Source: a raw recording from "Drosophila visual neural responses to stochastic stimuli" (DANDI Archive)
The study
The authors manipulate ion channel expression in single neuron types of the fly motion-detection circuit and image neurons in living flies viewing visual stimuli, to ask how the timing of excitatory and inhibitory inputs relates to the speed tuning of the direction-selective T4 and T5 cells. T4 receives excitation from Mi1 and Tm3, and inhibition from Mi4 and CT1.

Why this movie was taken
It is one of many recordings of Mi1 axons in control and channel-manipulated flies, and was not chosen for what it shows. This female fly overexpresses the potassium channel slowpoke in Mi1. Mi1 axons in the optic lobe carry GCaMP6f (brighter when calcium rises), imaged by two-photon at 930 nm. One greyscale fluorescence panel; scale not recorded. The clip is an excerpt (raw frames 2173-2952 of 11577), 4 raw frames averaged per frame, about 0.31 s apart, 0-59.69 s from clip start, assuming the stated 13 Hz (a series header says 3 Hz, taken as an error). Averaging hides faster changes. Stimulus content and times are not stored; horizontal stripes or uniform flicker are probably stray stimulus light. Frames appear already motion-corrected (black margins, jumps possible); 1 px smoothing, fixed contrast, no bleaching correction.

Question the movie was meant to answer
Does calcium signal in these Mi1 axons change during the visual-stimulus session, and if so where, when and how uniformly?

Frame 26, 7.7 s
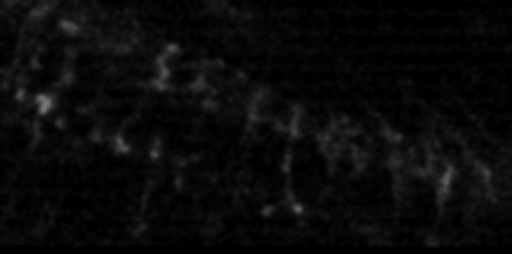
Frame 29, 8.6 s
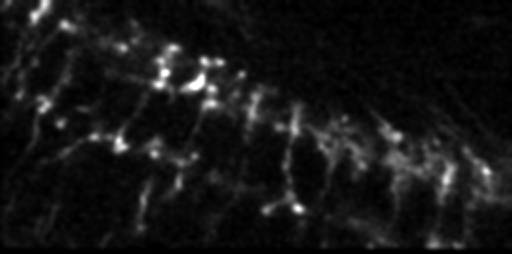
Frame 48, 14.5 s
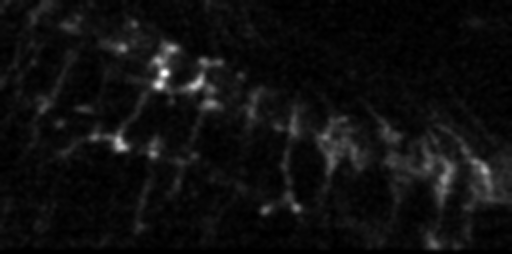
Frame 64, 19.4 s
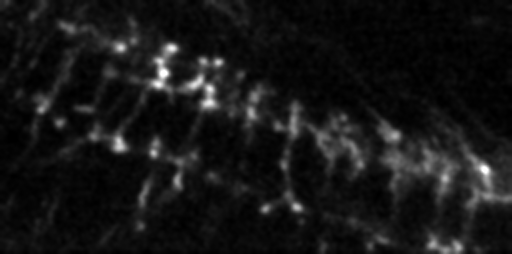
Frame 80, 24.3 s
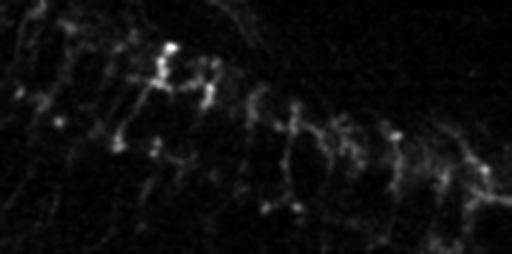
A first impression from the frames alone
Stray light may hold a recoverable record of the unsaved stimulus. Seen: the background alternates between regular striping and irregular flicker with the same roughly ten-second rhythm as Mi1 calcium, and light peaks at 28.6 and 30.8 s coincide with calcium peaks. The dataset concerns stochastic stimuli, so irregular flicker could be a noise stimulus and striping a steady display beating against the scan. Inference: intensity of arbor-free scan lines could give the stimulus waveform, and correlating it with varicosity signal might yield each column's temporal filter, the quantity the slowpoke manipulation should change.

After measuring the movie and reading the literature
Stray light keeps a trace of the stimulus
Faint display light leaking into the dark parts of all six fly-brain movies flickers and stripes in alternating blocks of about five seconds, and in four of the six its flicker predicts the neurons' calcium about 0.3 s later, so part of the unsaved visual stimulus is probably recoverable.

First, what is missing: no column's temporal filter and no slowpoke effect could be measured. Frames are 0.31 s apart, there is one control fly, and the stimulus log is absent. In one fly of six (rec_15982951) light did not predict later calcium in the strict test (r=-0.11).

Mi1 is an ON cell that relays light increments to the motion-detecting T4 cells, so interpreting these movies needs the light the fly saw. The first reader proposed that stray light preserves it. In all six movies the dark background alternates, about every five seconds, between irregular flicker and striping. In the main movie mean brightness is nearly equal in the two states while calcium doubles in flicker (1239 vs 640). One movie has a 26 s unlit period: there the pattern is absent although Mi1 still bursts, then it appears abruptly. So it is display light.

The refutation test was whether all correlation sits at zero lag, as leak predicts. It does not. With same-row background subtracted, epoch onsets dropped, drift removed within epochs and arbor glow removed, pooled light correlates with calcium at lag 0 (0.29) and one frame later (0.27) but negatively one frame earlier (-0.26); none of 1000 shuffles reached the asymmetry. Individually this holds in four of six flies: main, one other slowpoke, the control and NaChBac. A looser first version gave five of six. Dark pixels against dark pixels are symmetric, and so is the unlit period, where glow dominates.

Measurements against: one dark corner alone gave no significant +1 effect in the main movie; held-out prediction from past light was modest (0.33-0.44 in five flies, -0.11 in one), and the acausal score came close in main (0.29 vs 0.39) and exceeded it in rec_15982951; only 7 of 15 light peaks meet calcium peaks; the leftmost of eight strips in the main movie is no brighter in flicker (616 vs 607), so 'all columns' is wrong; and stripe phase is irregular in all six, so steady beating is too simple.

Could processing have produced it? Two-dimensional motion correction and fixed contrast could not create a row-locked pattern that appears with the light. Averaging four raw frames does mix lags within 0.31 s and distorts the row statistics, so the 33-50 ms hold is a model estimate; high-pass filtering adds negative side lobes, but symmetrically; clipping at the floor (about 4% of pixels in main) trims dark values. One 60 s excerpt per fly limits power.

Light contamination is known (PMC7515906), as is Mi1's fast ON response (PMC13211874). The source paper could not be opened. What remains is practical: the deposited raw frames probably hold a usable brightness record.

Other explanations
1. Leak alone, all at zero lag: about 5%. Against: same-row subtraction, positive +1 lag in 4 of 6 strict tests, symmetric dark-to-dark control in all six (e.g. main -0.21/-0.21). For: lag 0 is as large as +1, and rec_15982951 has lag 0 only.
2. Arbor glow in 'dark' pixels: real; strong in rec_15983139 (glow-removed light correlates 0.87 with raw, against 0.98-1.00 in others). In the dark part of rec_15983228 it gives lag-0 r=0.77, but symmetric (0.61/0.60). Removal halves some lag-0 values yet leaves the asymmetry. About 5% as the full account.
3. Shared 10 s rhythm or onset transients: about 5%. Against: persists after dropping onsets and detrending within epochs.
4. Motion or focus artefact: about 2%. Against: row-locked millisecond pattern, absent in the dark.
5. Spontaneous Mi1 activity: exists (bursts before light in rec_15983228) but does not explain the pooled locking; may dilute it.

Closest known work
Nearest opened: PMC7515906 (passages). It says stimulus light in the detection band makes an artefact in fly two-photon images, and filters it out. Same phenomenon, treated as a nuisance. What is left as new is using the leak as a lagged, row-timed stimulus record in this dataset.
PMC13211874 (opened, passages): Mi1 GCaMP6f with 20 Hz ternary noise, fast ON and slow OFF filter from a known stimulus. Same response type; the neural response here is therefore expected.
PMC9474608 (source; could not be opened): same cells and manipulation.
Searches for leak-based stimulus recovery gave nothing relevant; weak evidence of absence.

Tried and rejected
- Frozen noise across epochs or flies: maxima 0.28-0.64 at scattered lags on few frames (null SD 0.15-0.22); no common repeat.
- Fixed projector clock from stripe phase: no regular advance in 6 of 6.
- First lagged test with one dark region: in the main movie +1 was not significant (0.12, p=0.41); only lag 0 was (0.39, p=0.008). A corner samples few scan rows, so a full-frame estimate was used afterwards.
- First full-frame test counted 5 of 6 significant asymmetries; the strict version cut this to 4 of 6.
- Striping epochs: asymmetry weak or near nil in main (0.18/0.22 for -1/+1), rec_15983139 (0.42/0.47) and rec_15983228 (0.06/0.13).
- Row-resolved arbor lag curves differ between movies; no usable filter.
- Genotype difference: control peaks at +1, most slowpoke flies at 0, but one control and 0.31 s sampling; not claimed.

